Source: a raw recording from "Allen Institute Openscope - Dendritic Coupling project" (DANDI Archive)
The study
Awake head-fixed mice, free to run on a wheel, watch Gabor-patch sequences or natural movies they were habituated to, whose patterns are violated in later sessions. Two depths of a visual area are imaged at once to ask whether coupling between apical dendrites and somata depends on how well visual input matches predictions.

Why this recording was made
It is one of many sessions, not chosen for what it shows, and may be uneventful. Male mouse 661749 (Cux2-CreERT2;Camk2a-tTA;Ai93), 120 days old, area AM; GCaMP6f in layer 2/3 pyramidal neurons brightens as calcium rises with activity. Left: nominal 30 um, aimed at apical dendrites (may include upper somata). Right: nominal 167 um, aimed at cell bodies. Bright cells can ghost between panels. Clip 0 to 50.12 s, 160 frames, each averaging 3 raw frames (9.5 Hz), which blurs fast events; motion-corrected and denoised; contrast fixed separately per panel; scale not recorded. Movies: 'worms' forward 0.8-9.8 s; 'flower' reversed then forward 10.8-19.8; 'worms' reversed 20.8-29.8; 'flower' forward 30.8-39.8; 'Touch of Evil' forward then reversed 40.8-49.8; blank between. Running: near zero until about 12.5 s, then variable, up to 51 cm/s (2.5 s means), mostly stopping after about 42.5 s.
Question: does fluorescence at either depth change with the movies, playback direction or running, and do the two planes change together?

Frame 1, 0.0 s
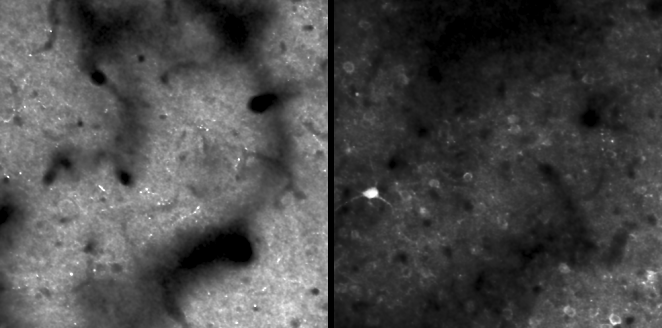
Layer 2/3 pyramidal neurons in visual area AM are being sampled at two levels of their input-output path. Their apical tufts near the pia collect largely long-range and feedback input, and their somata, lying deeper, combine this with basal input and fire. GCaMP6f reports the calcium that enters through voltage-gated channels during spikes, and in dendrites also through NMDA receptors and local regenerative events. The experiment asks whether familiar or reversed movies, and running, which raises arousal and gain in mouse visual cortex, move the two compartments together.

At this moment the screen is blank and the mouse is still, and most of the network looks quiet. In the deep plane, most visible somata are faint rings, because the indicator fills cytoplasm but is largely excluded from the nucleus. One soma is far brighter, with no dark nucleus showing and processes visible; its centre saturates the display, so whether indicator has entered the nucleus cannot be judged. It may be strongly active, or may simply overexpress indicator, and only its changes over time can tell. The superficial plane is a dense felt of unresolved neurites, with scattered bright puncta and short segments that are probably dendritic pieces or axonal boutons. Blood vessels exclude the indicator and appear dark; surface vessels probably also shade the deep tissue beneath them, so dimness there need not mean inactivity.

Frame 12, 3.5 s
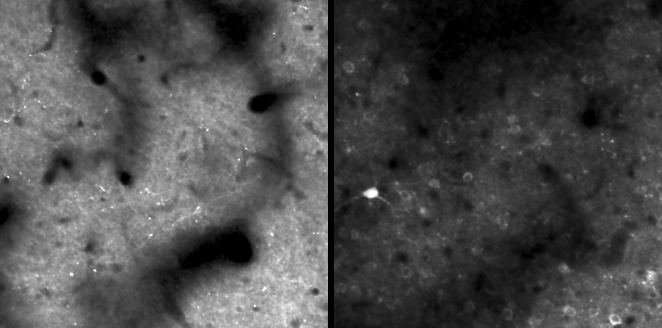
A few deep neurites fire around the start of the 'worms' movie at 0.8 s, while the layer 2/3 population stays near its resting level. A process at one edge of the deep plane is bright from 0.6 to 1.3 s, more than doubling, and so begins just before the movie does. A short process at the opposite edge, beside a cluster of bright cells, flares by about 70% at 1.6 s, and a separate punctum rises by about half at 2.8 s. Each rises within a frame or two and decays over about a second, as expected of brief spike bursts with GCaMP6f then releasing calcium. Most somatic rings do not change, and field-wide brightness stays within about 2% at both depths, so this is sparse firing. The mouse is at rest, so running plays no part.

In the superficial plane, one short neurite segment and some neighbouring puncta dim gradually over seconds, too slowly for the decay of a single brief GCaMP6f event. Waning repeated activity or slow drift of the fine texture could explain that, and nothing there follows the deep events.

The very bright deep neuron stays steady, which favours heavy indicator expression over bursts of firing, although display saturation could hide changes.

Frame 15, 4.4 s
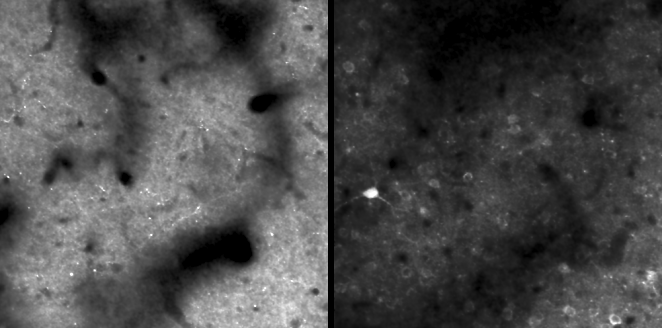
Neither compartment visibly changes its activity as the 'worms' movie continues forward and the mouse stays at rest. The superficial neuropil keeps its brightness, and its puncta and the thin process beside the large vessel remain traceable, with only small fluctuations. The deep somata keep their faint rings, and the very bright neuron and its processes stay steady.

Puncta that stay lit for nearly a second without a clear rise and decay are more likely to be indicator-rich boutons or dendritic pieces at a stable calcium level than sites of separate brief events, although sustained activity could look similar. This familiar stimulus at rest is probably driving only sparse firing, with single spikes too weak to lift these dim somata after averaging and denoising. With no clear transient at either depth, this stretch cannot test coupling; it mainly adds to the resting baseline for comparison once running begins.

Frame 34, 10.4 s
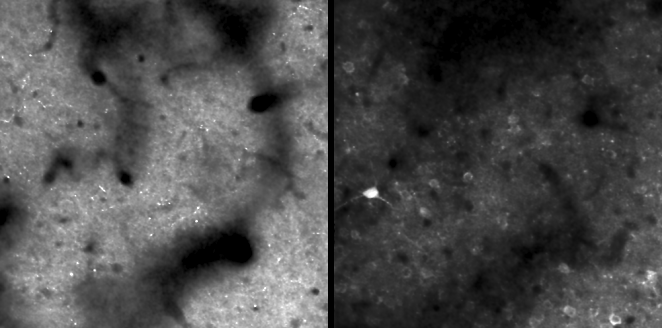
Two deep layer 2/3 neurons fire together during the later part of the 'worms' movie. One, previously lost in the shaded tissue beside a vessel, brightens from 6.9 s, peaks at 7.2 s about five times brighter than before and is nearly gone by 8.5 s, with fine dendrites lighting up around it. The other, an already visible soma well away from it, brightens by more than half over the same two frames and recovers slightly sooner. This rise and decay fits short spike bursts that open voltage-gated calcium channels, with calcium then cleared and GCaMP6f unbinding. The first cell's near-invisibility at rest shows that low resting calcium can hide functional cells here.

The short process at the edge of the deep plane, active at 1.6 s, flares again at 5.7 and 9.8 s. Those intervals of about four seconds within a single movie mark it as recurrently active rather than noisy.

Most neighbouring somata do not join in, so this is sparse firing with one small coincidence, and a single movie presentation cannot show tuning. The superficial neuropil shows no matching rise, but neither cell's tuft can be identified, so coupling remains untested. As the blank begins, both depths brighten slightly together.

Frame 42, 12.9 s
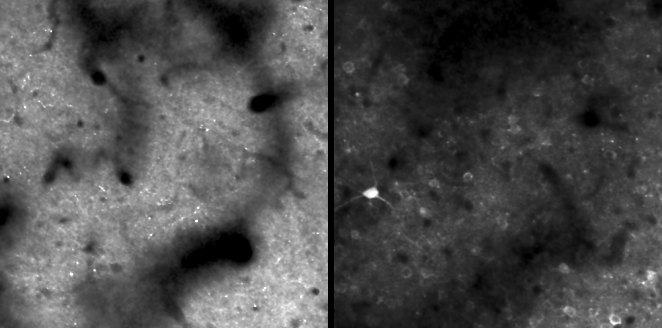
Both layers brighten slightly and together around the blank before the reversed 'flower' movie. Field-wide signal, measured above the display floor, climbs about 4% superficially and 5% in the deep plane between 9.1 and 11.0 s, and is still 3 to 4% above the earlier resting level at 12.9 s. The rise starts before the movie at 10.8 s and before running at about 12.5 s, so neither can have started it. It is too diffuse to pick out by eye.

Shared neuropil activity, for example from rising arousal, could produce it. So could a change common to both planes, such as blood absorption or laser power, since the dark vessel lumens rise in step. In layer 2/3 of mouse V1, an activity-independent GFP brightens by about 1% at locomotion onset through blood absorption [PMC12119086], so a few per cent is not proof of neural activity.

Against this background one deep punctum flashes at 11.3 s and another at 12.9 s. Some fine superficial processes become easier to trace near the end, and the very bright neuron reveals an extra process. Neither plane shifts abruptly then, so axial brain movement as running begins is not supported; fine texture drifts at least as fast in another mouse that never ran.

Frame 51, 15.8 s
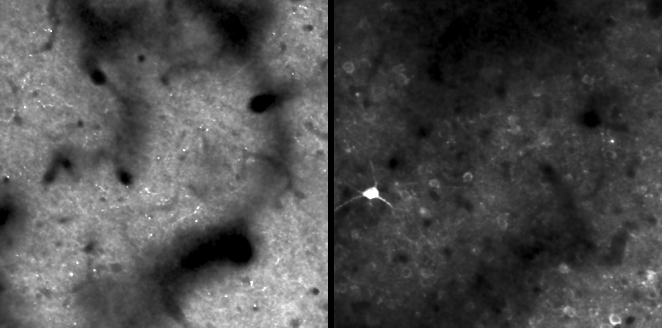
Individual layer 2/3 neurons become active after running begins, on top of a weak rise shared by both depths. A dim deep soma near the very bright neuron doubles in brightness from 13.6 to 14.2 s, peaking at 13.9 s, and is nearly back to baseline by 14.5 s, which fits a brief spike burst. A small deep punctum beside a vessel, faintly visible beforehand, flares at 15.1 to 15.4 s and is weaker by 15.8 s, probably a calcium event in a bouton or a piece of dendrite.

By 15.8 s the very bright neuron and several of its processes brighten together while nearby rings barely change. This selectivity favours spiking, with action potentials probably spreading back into its dendrites, over a focal shift. The cell is therefore active as well as probably indicator-rich, so its earlier steadiness did not mean it was unresponsive.

The field as a whole has also brightened, by about 4% superficially and 6% in the deep plane relative to the early rest, too diffuse to see by eye. Superficially, a few puncta and a short segment brighten by 15.8 s, but none can be traced to this soma. The shared rise began before running and a possible switch to forward playback overlaps here, so neither can be credited.

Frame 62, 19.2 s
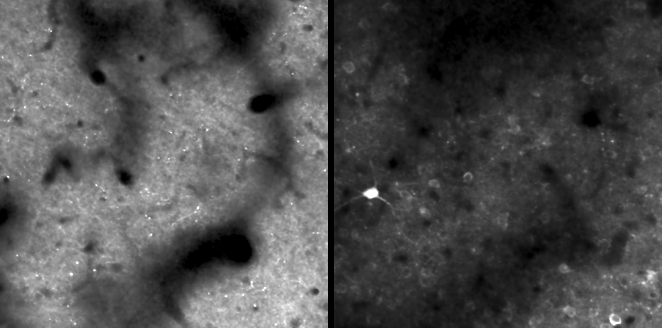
The very bright deep neuron peaks and returns toward rest. Its dendrites are brightest at 16.1 s, about two and a half times their baseline, have lost most of that by 17.0 s and are close to rest by 18 s. This shared decline fits calcium being cleared after back-propagating spikes, and supports spiking over a focal shift. The soma saturates the display, so its decline shows mainly as a shrinking saturated core, and the thinner dendrites are the better readout.

Both depths are meanwhile at their brightest so far, about 5% superficially and 7 to 8% deep above the early rest from 17 to 19 s. Most deep somata share this rise but do not exceed their surrounding neuropil, so it is a diffuse change rather than added somatic firing. Running is only gentle here, and the shared signal could be neuropil activity, blood absorption or a common instrumental change.

Other activity remains scattered. A punctum near the bright neuron's upward process flashes at 17.7 s, when the process at the far edge of the deep plane active at 0.9 s also rises, and at 19.2 s the ring-shaped soma at the lower edge brightens briefly by about a quarter. Superficially, a short segment below the large vessel dims over about the same period as the neuron, while separate puncta nearby brighten. With no traced connection, that overlap could be coincidence.

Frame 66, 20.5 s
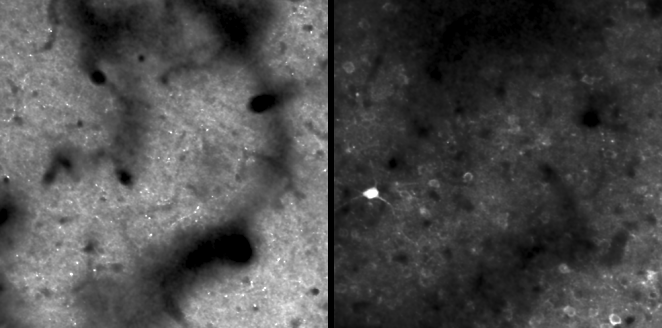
The signal shared by both depths fades as the forward 'flower' movie gives way to the blank at 19.8 s. From 18.9 to 20.5 s it falls by about 3% superficially and nearly 4% in the deep plane. The fall begins before the offset while running is still increasing, so it is neither a sharp offset response nor a simple consequence of speed. Superficial puncta near the smaller vessels persist with little change, as expected of indicator-rich boutons or dendritic pieces near a stable calcium level.

Some deep changes are cellular. The bright somatic ring at the lower edge dims after its small event at 19.2 s, which fits calcium clearance, and the punctum near the very bright neuron's upward process flashes again at 19.9 s. That neuron's own leftward and upward processes fade only slightly, in keeping with the general decline.

A short superficial segment beside the large vessel becomes harder to trace, but neither plane shifts abruptly, so axial movement is not needed to explain it. Dimming at both depths is not evidence of dendrite-soma coupling, because it covers the whole field, vessels included.

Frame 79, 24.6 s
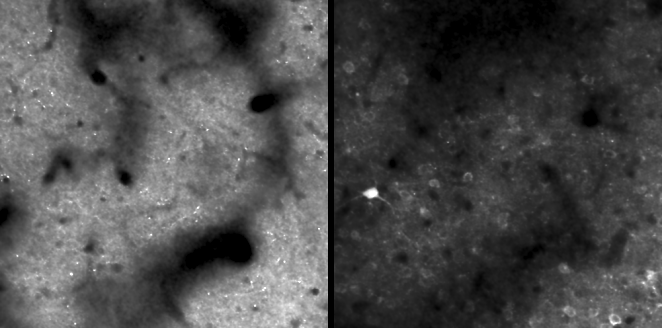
The layer 2/3 network shows no rise to the reversed 'worms' movie starting at 20.8 s, although the mouse now runs hard. The field-wide signal settles to about 1 to 3% above the early rest at both depths, well below its level during gentle running a few seconds before, even as running speeds up to about 44 cm/s. Deep transients are also at their fewest, with almost none between 22 and 24.6 s. In this stretch running therefore neither recruits cells visibly nor lifts the neuropil in proportion to speed. The forward version also produced no widespread rise at rest, but direction and running differ together, and sparse spikes could still be lost in averaging and denoising.

The remaining changes are local. One superficial punctum brightens by about a quarter at 21.1 s and fades within a second or so, with no deep partner. The bright ring at the deep plane's lower edge is slightly dimmer by the end, and fine processes of the very bright neuron vary in clarity by amounts no larger than the general texture drift. This gives no paired transient with which to test dendrite-soma coupling.

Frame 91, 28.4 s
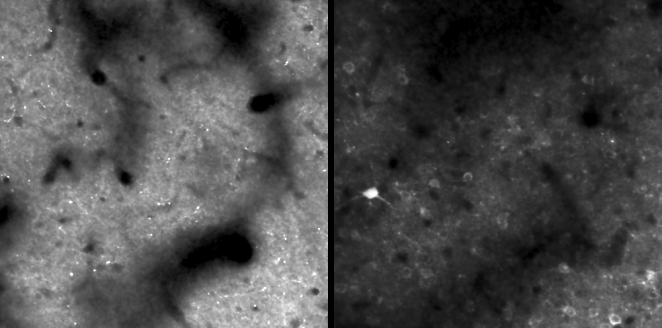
Two recurrently active deep structures fire in succession during the reversed 'worms' movie, while the rest of the layer 2/3 network stays near baseline. The short process at the edge of the field, next to a cluster of bright cells, rises from 24.6 s, peaks at 25.2 to 25.5 s at more than twice its baseline and is nearly back by 26.5 s, with a second fragment beside it following the same course. It flared three times at rest during the forward 'worms' movie, at 1.6, 5.7 and 9.8 s, and this event is the largest, which fits a longer spike burst in a dendrite whose soma lies out of view. The punctum below a deep vessel, last active at 15.4 s, peaks at 25.8 s and declines over the next second. Fainter points around it brighten with it, so it probably belongs to a larger neurite or a cell just out of focus. The staggered peaks and steady surroundings argue against a focal shift, but do not show that one drives the other.

Superficial neuropil shows no matching rise. A short segment there is easier to trace by 28.4 s, too late to pair with either event. The edge process has now fired in both playback directions and both at rest and while running, so it needs neither reversal nor locomotion.

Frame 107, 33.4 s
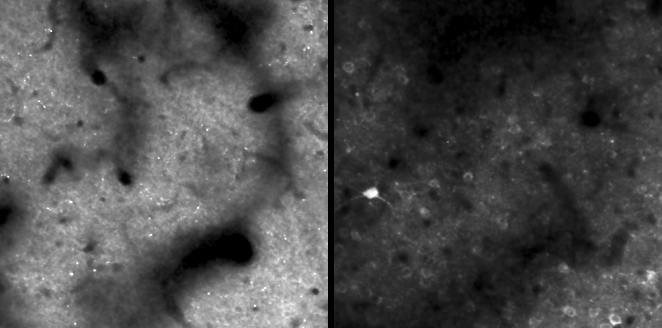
Both depths brighten together toward the end of the reversed 'worms' movie and fade again across the blank at 29.8 s and the forward 'flower' movie that starts at 30.8 s. The shared signal reaches about 3% superficially and 4% deep above the early rest between 29.6 and 30.3 s, then drops to about 1% above and 1% below it by 33.4 s. It crosses both transitions without a step at either, so it is not an onset or offset response, and running is steady or slowing throughout.

Local deep activity is clearer. The punctum below a deep vessel that fired at 15.4 and 25.8 s fires again, more weakly, at 31.8 s and is nearly back by 32.5 s. A second punctum beside another vessel peaks in the same frame and a third, small one at 32.2 s. Such brief rises fit calcium events in boutons or dendritic pieces.

Superficially, a pair of puncta at a vessel margin brighten from 31.2 s and fade slowly over the next two seconds. They begin before the deep events, lie far from them and last longer, so the overlap is probably coincidence. Other superficial puncta dim as another neurite becomes easier to trace, at the ordinary pace of the texture drift, and this is not evidence of coupling.

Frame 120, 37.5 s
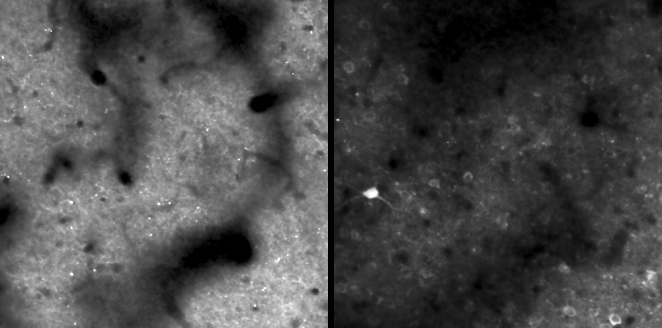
Small superficial structures show scattered local activity as the forward 'flower' movie continues and running speeds up again, but neither depth shows a population response. A punctum beside the large vessel brightens by about 30% from 35.6 to 36.2 s. Between two vessels, a short oblique segment brightens around 36.3 to 36.9 s and weakens by 37.5 s, while a separate punctum nearby emerges around 36.6 s and stays bright to 37.5 s. Their staggered timing fits calcium entering individual boutons or dendritic pieces at different moments, and argues against one tuft-wide event.

In the deep plane, a punctum at the edge of the field, faint before 37 s, rises by about 40% at 37.2 s and doubles by 37.5 s. It could be a calcium event in a neurite, but its decay is not yet seen, and nothing links it to the superficial puncta that are bright then.

The shared field-wide signal stays within about 1% of the early rest superficially and 2% deep, even though running rises from about 11 to 41 cm/s around 35 s. Faster running therefore brings no immediate gain in overall fluorescence here. Near-coincident flashes without traceable anatomy still do not demonstrate dendrite-soma coupling.

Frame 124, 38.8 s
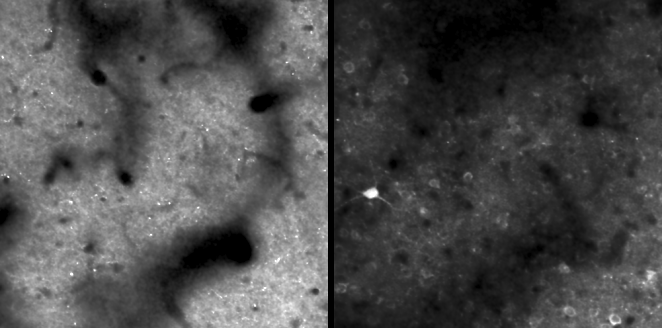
The deep punctum at the edge of the field now completes its calcium transient. It keeps climbing to about two and a half times its baseline at 38.1 s, weakens by 38.5 s and has lost most of the rise by 38.8 s, while the tissue around it barely changes. A rise lasting nearly a second supports several spikes rather than one, followed by calcium clearance and GCaMP6f unbinding in a small neurite, probably a bouton or piece of dendrite.

As it fades, a pair of deep ring-shaped profiles elsewhere at the same edge of the field brightens suddenly at 38.8 s by up to two thirds. Their decay is not yet seen, but the size and suddenness fit a spike burst in one or two somata.

The rest of the layer 2/3 network shows no population response late in the forward 'flower' movie, during the fastest running. Superficial puncta beside the large vessel mostly persist through the deep punctum's decay, and the very bright neuron shows no clear burst. Neither deep event has a convincing superficial partner, and single events cannot be credited to the movie or running.

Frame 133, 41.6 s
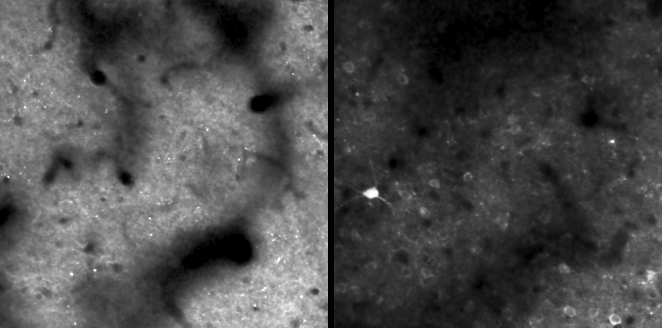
Several deep structures fire within half a second of 'Touch of Evil' starting at 40.8 s. The punctum beside a vessel that was active at 15.4, 25.8 and 31.8 s flares from 41.0 s to its largest size at 41.3 s and is shrinking at 41.6 s. A process beside another vessel and a small punctum near the edge of the field peak in the same frame, and the margin of the very bright soma brightens a little. Fast, confined rises in separate places fit spike-driven calcium entry in a small group of neurites. Their timing is compatible with a movie-onset response, but the punctum has fired before without an onset, and one coincidence cannot separate a response from spontaneous co-activity.

The network as a whole shows no matching response. Field-wide signal at both depths had already risen to about 3% (superficial) and 4% (deep) above the early rest by 39.7 s, just before the end of 'flower' and during the fastest running, and is falling gently across the blank and the new movie. No superficial structure pairs with the deep flares, so this group gives no evidence of dendrite-soma coupling.

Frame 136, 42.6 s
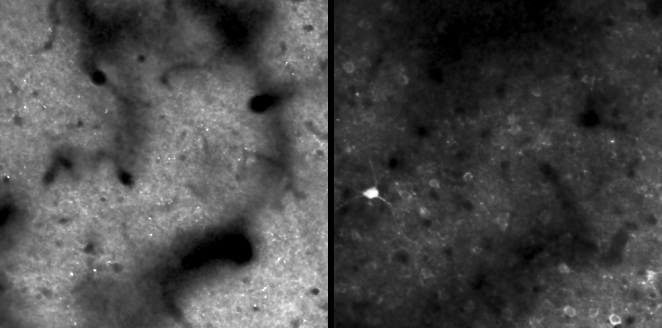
The deep punctum beside the vessel is now in the recovery phase of its calcium transient. It shrinks and dims steadily from 41.6 to 42.2 s, then more slowly to 42.6 s, when a small bright core remains. The fast flare followed by a decline lasting more than a second fits a strong burst, with calcium being pumped out while GCaMP6f slowly unbinds. The structure was already faintly visible before the event, but the core is still brighter than it was then, so recovery is not complete. The nearby vessel keeps its outline throughout, which argues against focal drift as the cause of the dimming.

Faint fragments around it also weaken. They follow the same time course and could belong to the same neurite, but no continuous process links them.

The rest of the network drifts down slightly as 'Touch of Evil' continues and running ends. Both depths lose about 2% of their field-wide signal within the second, with superficial puncta and most deep somatic rings keeping their pattern. The punctum's decay has no visible superficial partner, and one event still cannot establish a response to movie onset.

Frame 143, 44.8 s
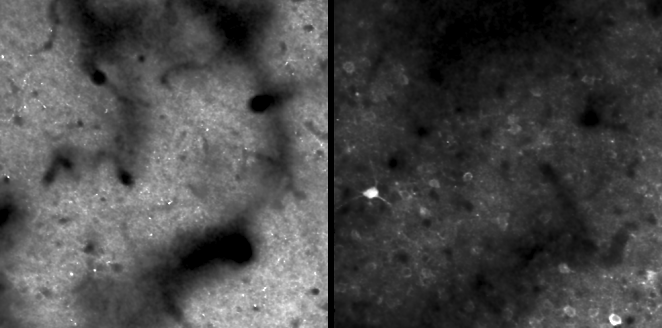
A deep layer 2/3 neuron, the ring-shaped soma at the lower edge, fires strongly about 2.5 s into 'Touch of Evil', and a superficial structure joins it. The soma begins to brighten at 43.2 s, appears filled at 43.5 s with a short process leading away from it, and regains its dark nucleus by 44.4 to 44.8 s. This fits a spike burst with rapid calcium entry and slower clearance. The filling is probably display saturation plus out-of-focus cytoplasm. Nearby somata do not join in.

Directly above it, a small branched superficial spot rises from 43.2 s, peaks at 43.5 s and is gone by 44.4 s, the largest superficial event so far. A separate superficial punctum about one soma width away follows the same course. A ghost is unlikely: the spot is smaller than the soma and off its centre, fades sooner, and the punctum lies over no bright deep structure, while the very bright neuron's burst left no such mark. The best reading is calcium entering this cell's apical branches, probably from back-propagating spikes. In layer 5 cells of mouse V1, tuft and somatic transients are strongly coupled [PMC6974354]. No trunk is traced here and the order cannot be resolved at 0.3 s per frame, so this is one candidate pair, not proof.

A short segment elsewhere in the superficial plane also brightens weakly from 43.5 s. The deep punctum beside the vessel fades further. Running has mostly stopped, but one burst cannot be tied to that or to the movie.

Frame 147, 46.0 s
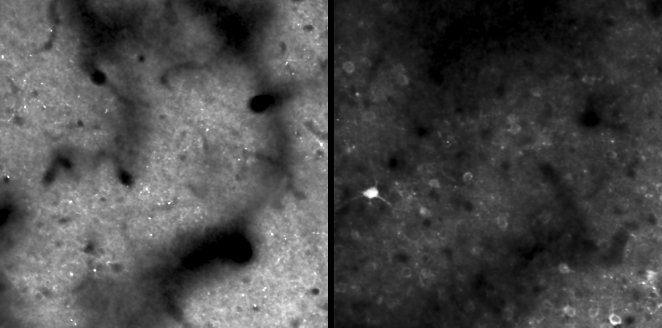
The deep neuron at the lower edge finishes recovering from its burst. About a quarter of its rise remains at 44.8 s and it reaches its earlier ring-like baseline by about 45.4 s, as expected when calcium is extruded and GCaMP6f unbinds after spiking stops.

A separate calcium event begins in the short process at the field's edge, beside the cluster of bright cells. It is weak through 45.1 s, nearly doubles at 45.4 to 45.7 s and is fading by 46.0 s. This is the process that flared at 1.6, 5.7, 9.8 and 25.2 s, so it is a recurrently active neurite. The rise falls near the midpoint of 'Touch of Evil', where playback may reverse, but it has fired in several movies and a single event here cannot show a response to direction.

Superficially, the short segment near the edge that brightened at 43.5 s rises again, by nearly 30% at 45.7 to 46.0 s. That is within one frame of the deep process's peak, but the two lie far apart and the segment did not follow the process at 25.2 s, so they are probably not partners. Neither depth shows a population response as running mostly stops, and the shared field-wide signal is 1 to 3% below the early rest.

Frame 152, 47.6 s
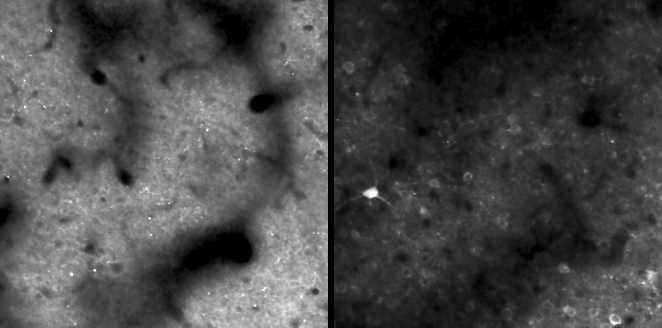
Layer 2/3 activity settles as the second half of 'Touch of Evil' plays with the mouse mostly still. The deep neuron at the lower edge keeps its ring with a dark nucleus and shows no second large burst. The short process at the field's edge stays weak after its event, consistent with calcium having been largely cleared. One bright profile at that same edge, farther up the cluster, brightens by about 40% at 47.0 s and fades by 47.6 s, a brief separate event.

The superficial changes remain local. One punctum below the paired small vessels is bright through about 46.3 s and dim from 47.0 s, while others nearby persist, so calcium decay in a single bouton or dendritic piece is plausible. The short segment at the edge, bright at 45.7 to 46.0 s, is back to baseline by 47.0 s. A fast rise and a fall within about a second, with no abrupt change in the rest of the field, fit calcium clearance better than axial movement.

Both depths also dim together, from about 1 to 2 to about 5% below the early rest in the deep plane and from near zero to 2% below superficially. No superficial and deep transient can be paired.

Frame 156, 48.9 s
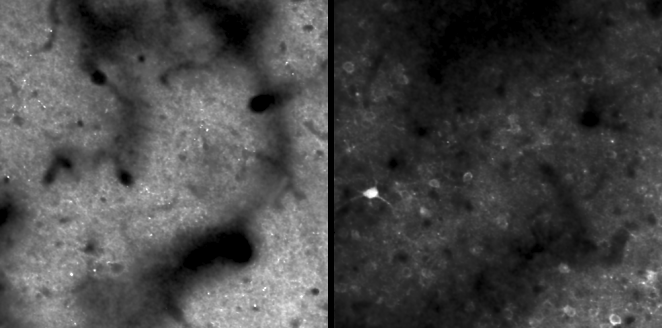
Both depths reach their dimmest level as the second half of 'Touch of Evil' nears its end and the mouse moves little. Field-wide signal is about 4% below the early rest superficially and 6% below it in the deep plane. The pattern of neuropil, puncta and somatic rings is kept, so this is a diffuse fading rather than loss of particular cells. Lower arousal after running could reduce neuropil activity, but bleaching, blood absorption or a common instrumental drift would look the same.

Cellular activity is sparse. The very bright neuron keeps its main processes without a new burst, and the lower-edge neuron keeps its ring and dark nucleus. One superficial punctum near a branching vessel weakens from about 48.2 s and is faint by 48.9 s, which could be calcium clearance in a bouton or dendritic piece or slow drift of fine texture. The deep punctum below a vessel, active at 15.4, 25.8, 31.8 and 41.3 s, stands out a little more by 48.9 s, but it has risen slowly by less than a fifth, unlike its earlier flares.

The quiet after running is therefore not identical to the quiet before it: the somatic pattern is similar but the shared background is lower. No paired event tests coupling in this stretch.

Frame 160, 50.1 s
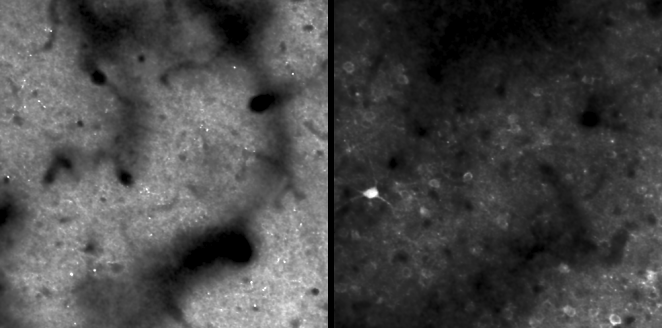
The layer 2/3 network shows no visible population response as 'Touch of Evil' ends at 49.8 s and the screen goes blank, although the 0.3 s that follow leave little time to see an offset response. Both depths stay at the low level reached a second earlier, about 4% below the early rest superficially and 6% deep, with the pattern of neuropil, clustered puncta and somatic rings unchanged. The very bright neuron keeps its processes without a new burst.

The deep punctum below a vessel stays slightly above its baseline with hardly any decline by 50.1 s, so this was no burst of the kind it showed before. Superficially, a punctum near the upper large vessel rises from 49.2 s to about one and a half times its baseline by 50.1 s. No bright deep structure lies at the matching place, so a ghost is unlikely, but its decay goes unseen and it pairs with nothing deep.

Across the clip, discrete activity is sparse and local. The two depths do share a weak field-wide signal that rises, falls and ends low without following movie, direction or speed in any simple way. One superficial spot joined a deep soma at 43.5 s, a single candidate for dendrite-soma coupling.

